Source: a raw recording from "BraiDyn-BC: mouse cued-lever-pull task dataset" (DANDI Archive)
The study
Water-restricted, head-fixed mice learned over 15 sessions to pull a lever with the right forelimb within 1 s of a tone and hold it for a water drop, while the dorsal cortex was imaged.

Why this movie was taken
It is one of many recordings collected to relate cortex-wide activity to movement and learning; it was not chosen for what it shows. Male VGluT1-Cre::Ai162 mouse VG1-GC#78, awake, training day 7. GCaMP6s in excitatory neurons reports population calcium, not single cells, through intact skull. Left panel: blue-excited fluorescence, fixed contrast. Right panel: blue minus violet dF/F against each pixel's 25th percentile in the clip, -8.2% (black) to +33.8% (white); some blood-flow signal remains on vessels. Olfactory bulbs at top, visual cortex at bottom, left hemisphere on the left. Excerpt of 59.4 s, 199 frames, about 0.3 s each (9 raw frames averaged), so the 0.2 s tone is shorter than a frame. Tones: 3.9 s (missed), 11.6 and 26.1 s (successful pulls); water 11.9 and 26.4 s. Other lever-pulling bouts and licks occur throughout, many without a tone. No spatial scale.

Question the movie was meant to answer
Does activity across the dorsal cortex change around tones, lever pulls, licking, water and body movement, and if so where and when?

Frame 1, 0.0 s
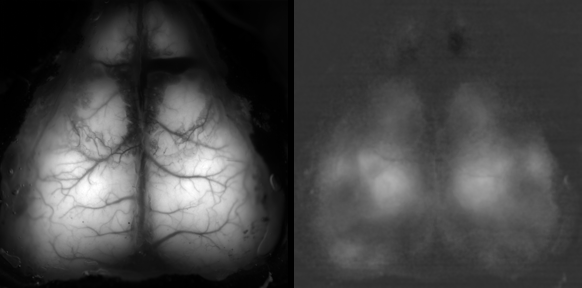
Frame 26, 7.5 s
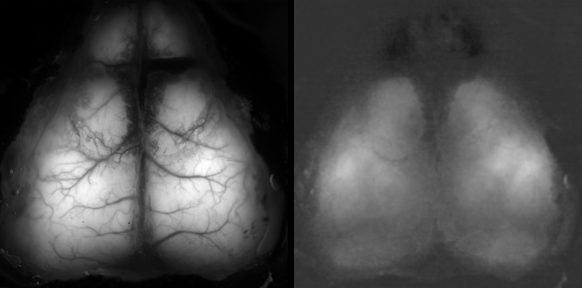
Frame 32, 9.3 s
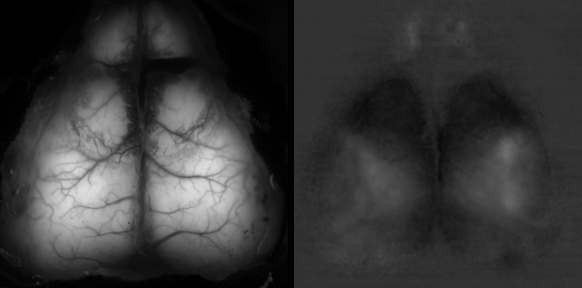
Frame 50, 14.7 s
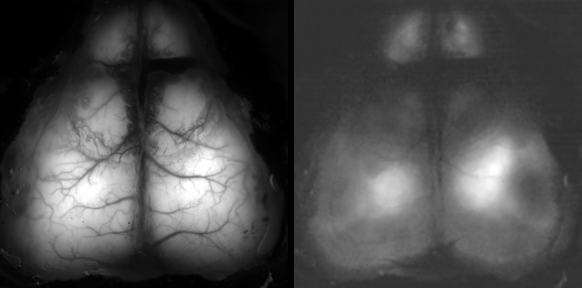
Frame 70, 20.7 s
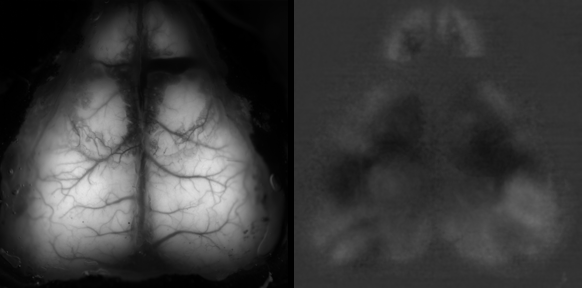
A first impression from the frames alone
A 3 s frontal and lateral plateau after the missed tone, without recorded pulling or licking. Frontal and lateral cortex hold a strong bilateral signal from about 4.5 to 7 s, with no pull or lick until 7.1 s and low body movement until 6 s. Other frontal activations here last about a second or less. It follows the only missed tone, although the rise began before it. It could be a prepared pull held back or not released, a long whisking or attentive state, or delayed action. Its lateral end, judged by eye, overlaps the spot that is low during limb responses (14.7, 55.8 s) and lights up at 54.3 s. Whisker cortex may therefore be sustained here, rather than only the mouth and forelimb cortex named in the notes.

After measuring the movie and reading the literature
One long frontal plateau around a missed tone
In one of 59 pull-free pauses, around a tone the mouse did not answer, motor and probably face-sensing areas on both sides of its brain stayed strongly active for about three seconds until it pulled the lever, and without face video we cannot tell preparation from an unseen movement.

What this report cannot do is say why the event happened. No face or paw video was available, and it is a single event: 1 of 59 pull-free gaps in six movies, 1 of 20 lasting 4 s or more.

The observation is real. Left frontal signal climbed from 1.6% at 3.0 s to 18-20% and stayed there until the lever moved at 7.1 s, on both sides, while a lateral band grew to 22-24%. Frontal activity exceeded half its peak level for 4.2 s, against 0.9 s elsewhere in this clip.

Could processing have made it? The image did not move. Uncorrected blue fluorescence shows it too: 11.3% sustained, 4.8% at most elsewhere. Subtraction adds about 3-4 points. Averaging nine frames cannot create a 3 s event, but hides whisking or jaw rhythms. The excerpt hides earlier history, and baseline choice sets the zero. Measuring height against a reference that excludes the plateau leaves the result unchanged.

Two details change the reading. The rise began before the tone: 5.6% at 3.6 s, tone at 3.9 s. And it ended with action: frontal signal fell as the mouse pulled and licked, and limb cortex, flat until then, rose to about 20%. So the tone cannot have started it, although it may have added to it.

The lateral peak is in front of the patch that goes dark during limb responses, where nose and mouth cortex is expected; it spreads into the presumed whisker field later. Area names are inferred.

No other movie matches it (0 of 5), and the one other true miss lacks it. Shorter relatives occur in the same mouse around answered tones, so misses are not required.

My best guess is an unusually long activation of the ordinary mouth and forelimb network before an uncued pull, with movement that the sensors missed, about 45%. Several measurements weaken it. Similar maps come just before or at only 13 of 30 other pulls, against 25-32% by chance; raised frontal activity before 7 of 9 tones is not clearly above the roughly 50% chance. Ordinary pulls have no long ramp. The load sensor was low. This was also the longest pull-free gap. A still, withheld pull remains possible, about 20%.

The nearest paper opened, PMC8285666, found widespread delay activity mostly tied to anticipatory jaw movement, leaving a focal frontal part in still trials. What is left as new is one single-trial example. The passages of the source paper read do not report it. Video from 3 to 7 s, and all misses and late pulls, would decide.

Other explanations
1. Movement-free preparation or a withheld pull: about 20%. For: no sensed pull or lick, low load signal, limb area quiet, ends at action, frontal first. Against: strong, growing lateral component; published movement-free delay activity is focal to ALM (PMC8285666); no plateau in the other miss.
2. Sustained whisking alone: about 12%. For: frontal plus lateral pairing, late spread into the presumed whisker field. Against: lateral peak anterior to that field, and in front of the brief flashes at 1.8, 29.4, 49.8, 54.3 s.
3. Response caused by the missed tone (error, surprise, attention): about 5%. Against: starts before the tone; 0 of 1 other misses shows it. The tone could still have added to it.
4. Internal cortical state or abnormal activity: about 8%. For: occurs once; a brief flash at 1.8 s precedes it. Against: long, stepwise rise ending at the pull; authors report no short large events in their animals.
5. Blood flow, movement, or display artefact: about 3%. Against: raw blue, shift and saturation checks. The violet trace was not available.
About 7% is left for causes not listed.

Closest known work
Nearest: PMC8285666 (Esmaeili 2021; passages opened). Same: wide-field imaging, sustained frontal activity before a withheld action; widespread delay activity mostly goes with anticipatory jaw and tongue movement. Differs: 1 s imposed delay, averages; delay activity absent in misses, confined to ALM when the jaw is still.
PMC8186564 (Orsolic 2021; passages opened): sustained motor-cortex activity without licking or wheel movement, modulated by temporal expectation; visual task, regression; whisking and posture noted as confounds.
PMC9671502 (Mitelut 2022; passages opened): cortical activity predicts self-initiated lever pulls 3-5 s ahead; decoding and averages; reports motor cortex inhibition from about 5 s before pulls, opposite in sign.
PMC5196025 (whisker motor cortex; abstract only): lead for the whisking rival.
PMC12307678: source, opened in part.
Left as new: one single-trial example lasting about 3 s before the pull, with a lateral partner.

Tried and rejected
Map stability as a unique mark: rejected; limb maps are stable as long or longer (4.5 s at 16.8 s).
Pre-tone frontal rise as a rule: not established; 7 of 9 tones in this mouse against about 50% chance; weak in averages and other mice, with only 3-35 comparison windows.
Plateau-like map before ordinary pulls: 13 of 30 (6 of 9, 3 of 10, 4 of 11) against 25-32% chance; weak.
Slow pre-pull ramp: averages rise only about 0.3-0.6 s before the pull in this clip.
Link to misses: 1 of 2 true misses; the third unrewarded tone was a too-short pull in another mouse.
Height relative to the 99th percentile was partly circular, because the plateau sets it; redone with the plateau left out, same result.
Lateral delay as proof of sensory feedback: not used; the left lateral box half-rises with left frontal cortex (both 4.2 s).

